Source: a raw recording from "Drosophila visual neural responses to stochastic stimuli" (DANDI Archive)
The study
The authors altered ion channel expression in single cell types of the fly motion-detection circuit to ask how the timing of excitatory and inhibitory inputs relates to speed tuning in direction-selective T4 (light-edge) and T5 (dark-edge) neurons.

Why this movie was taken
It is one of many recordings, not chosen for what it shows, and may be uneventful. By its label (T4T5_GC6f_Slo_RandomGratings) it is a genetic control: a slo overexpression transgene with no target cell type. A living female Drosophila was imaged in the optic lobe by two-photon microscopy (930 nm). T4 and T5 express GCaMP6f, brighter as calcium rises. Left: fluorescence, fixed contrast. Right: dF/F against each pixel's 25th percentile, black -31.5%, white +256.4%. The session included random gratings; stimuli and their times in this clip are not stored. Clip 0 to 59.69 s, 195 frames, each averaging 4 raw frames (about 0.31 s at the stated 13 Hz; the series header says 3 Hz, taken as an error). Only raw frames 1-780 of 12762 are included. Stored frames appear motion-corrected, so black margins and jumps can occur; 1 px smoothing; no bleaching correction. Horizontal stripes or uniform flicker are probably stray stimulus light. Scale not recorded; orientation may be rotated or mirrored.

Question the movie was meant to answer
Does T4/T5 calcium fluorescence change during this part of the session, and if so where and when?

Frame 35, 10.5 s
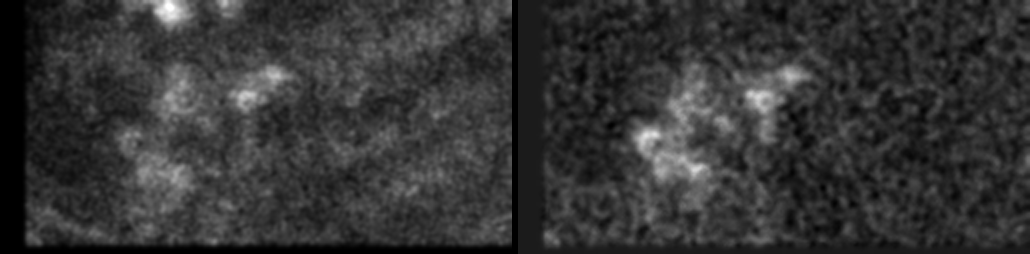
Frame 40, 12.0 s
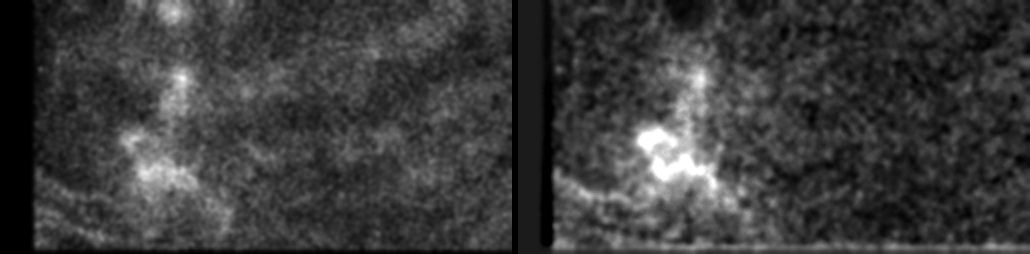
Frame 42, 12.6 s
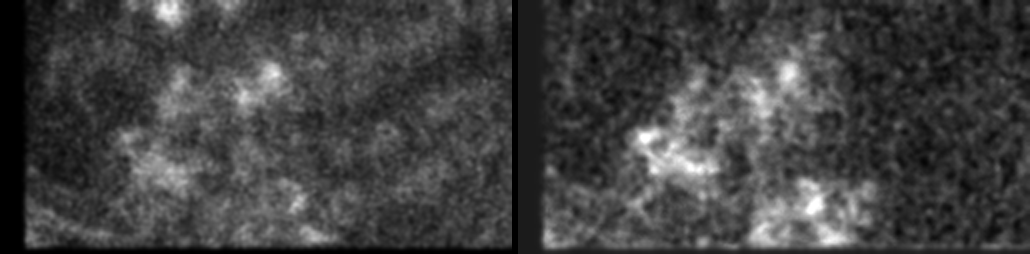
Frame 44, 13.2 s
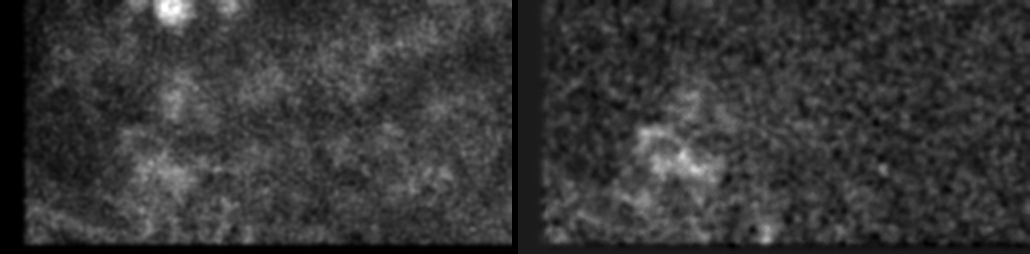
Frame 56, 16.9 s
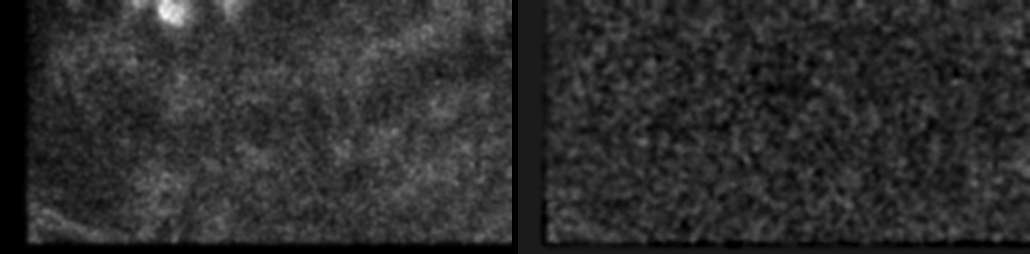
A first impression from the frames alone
Main events alternate between two types: hook with pre-rise and slow decay, then compact lobes with no pre-rise and fast decay. Seen: the events near 12 and 35 s share a weaker fixed rise around the hook beforehand (8.9-11.1 and 33.2-34.2 s), a saturating hook and a decay lasting seconds. Those near 24 and 47 s start from near rest, saturate compact lobes and end in about a second. Direction follows a different order: away, away, toward, toward. The final rise from 56.9 s resembles the hook pre-rise, as alternation predicts. Inference: direction may be crossed with a second stimulus property, such as light versus dark edges (T4 versus T5), speed or contrast. The hook rise at 28-29 s, with no wave after it, does not fit neatly.

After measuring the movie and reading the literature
Fly motion cells follow alternating light-dark sweeps
The alternating calcium events follow a schedule shared by six of six flies, probably a screen that brightens and then darkens in one sweep direction and again in the other, but no stimulus record was available to prove it.

What could not be tested comes first: there is no stimulus record and no raw data after 59.7 s, so the cause of the alternation is inferred, and the first reader's prediction of a later hook event is untested.

T4 and T5 cells report moving light and dark edges. The reader saw four main events alternating between a hook-centred type with a pre-rise and slow decay and a compact type without, and guessed that direction was crossed with a second stimulus property such as edge polarity.

The alternating pre-rise is real here: it precedes or forms 3 of 3 odd events and 0 of 2 even ones. Waves run one way at 12 and 24 s and back at 35 and 47 s.

The typing needs correcting. The lower lobes fire equally at 12.6 and 24.6 s and the ring group at 34.5 and 46.8 s, with similar decay, so lobes mark direction. Slow decay is confined to the hook, 1.05 and 0.70 s against 0.34 s, and even that vanishes in a larger automatic patch. Much of the long tail is raised background.

Other flies give the strongest evidence. Six of six share the event times, so the sequence is imposed from outside. In five of five measurable movies the least responsive pixels are brighter at 16-20 and 40-44 s than at 30-32 and 53-56 s, more alike between flies than time-shifted traces. I infer a screen that brightens from 8, 32 and 56 s and darkens from 20 and 44 s. With the reversal after two epochs, this suggests light and dark edges in one direction and then the other. All four directions fit in three of six movies; two more agree in the three usable events, and one does not fit.

Several results speak against a simple reading. The background step is roughly independent of pixel brightness in only two of six movies, so calcium or focus contributes. The hook also rises at 28 s, when the screen should be dark. No other measurable fly shows the slow/fast split.

Processing is an unlikely source. Four-frame averaging and smoothing blur timing below about 0.3 s, and motion brightens the borders, but neither makes moving patches that reverse. The short excerpt does limit the count to four events and one partial rise.

Light versus dark edges are a usual way to sort T4 from T5 in such recordings, and T4/T5 polarity and direction are established. The source paper could not be opened. What remains is a hook patch in one fly, perhaps ON-dominated or viewing the sweep's start; similar onset patches elsewhere cannot be told from an early sweep. The finding is best read as an ordinary edge probe.

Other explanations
1. Alternation of speed or contrast, not light versus dark: does not by itself predict an alternating floor (5 of 5 movies). About 8%.
2. The floor is tonic calcium or focus, and something else alternates: supported by the non-constant step in 4 of 6 movies and by a paper from a related set-up saying filters keep stimulus light out; weakened by steps locked to the same times in 5 of 5. About 10%.
3. Spontaneous or state-driven alternation: against it, the common clock in 6 of 6 flies. Under 1%.
4. Motion, averaging, smoothing or clipping artefact: under 2% for the main events (patches of fixed shape, reversing order; at most 1.2% of panel pixels clipped). Small shifts do explain bright lower and left borders.
5. General ON-slow, OFF-fast kinetics: 0 of 4 measurable other movies show it. Rejected as a general property.

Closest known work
Nearest: PMC10522332 (opened, passages): two-photon, 930 nm, 6-13 Hz, three screens over 270 degrees; T4 and T5 ROIs told apart by responses to light versus dark edges. Same: likely probe type. Differs: no sequence or timings in the passages read, and says filters kept stimulus light out of the images.
PMC13211874 (opened, passages): T4/T5 recordings always began with ON and OFF edges in four directions, used to pick axon terminals. Same: stimulus class at session start. Differs: other laboratory; 20 deg/s.
PMC5582866 (opened, passages): T4 responds to brightness increments, T5 to decrements, four direction subtypes; ON and OFF edges used to measure direction selectivity. Same: polarity by direction. Differs: no hook-like patch in those passages.
PMC8371135 (opened, passages): T5 inputs and ON/OFF receptive fields; no counterpart to the hook there.
PMC5047565 (opened, passages): gratings in lobula plate regions; no edge alternation there.
Left as new: nothing beyond one fly's hook patch.

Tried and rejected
Event-wide decay difference: rejected. Pre-rise map as a general feature: the 8-32 s map r is 0.81 in main but -0.50 to 0.22 elsewhere; other4, other5 and other6 share the 8 and 56 s maps (0.49, 0.53, 0.93), other3 hardly (0.16), other2 not (-0.23). Peak maps by polarity: weaker than by direction in nearly all comparisons, but other3 has 12-35 s 0.14 against 35-47 s 0.12, and main 12-35 s 0.30 against 12-24 s 0.18. Row stripes: peak with the calcium events, not an independent stimulus marker. Time maps against my reading: other5 12-24 s -0.71 (few pixels) and other6 12-24 s -0.29, 35-47 s -0.30; by slope other6 12 and 35 s run the same way (0.47, 0.41). Other2 after 30 s: black margins corrupt; restricted to a clean area its 35 s wave reverses (r -0.83) and 47 s has no usable patch. Hook-like patches in other flies: found but not slow-decaying after light events (0.17-0.56 s).

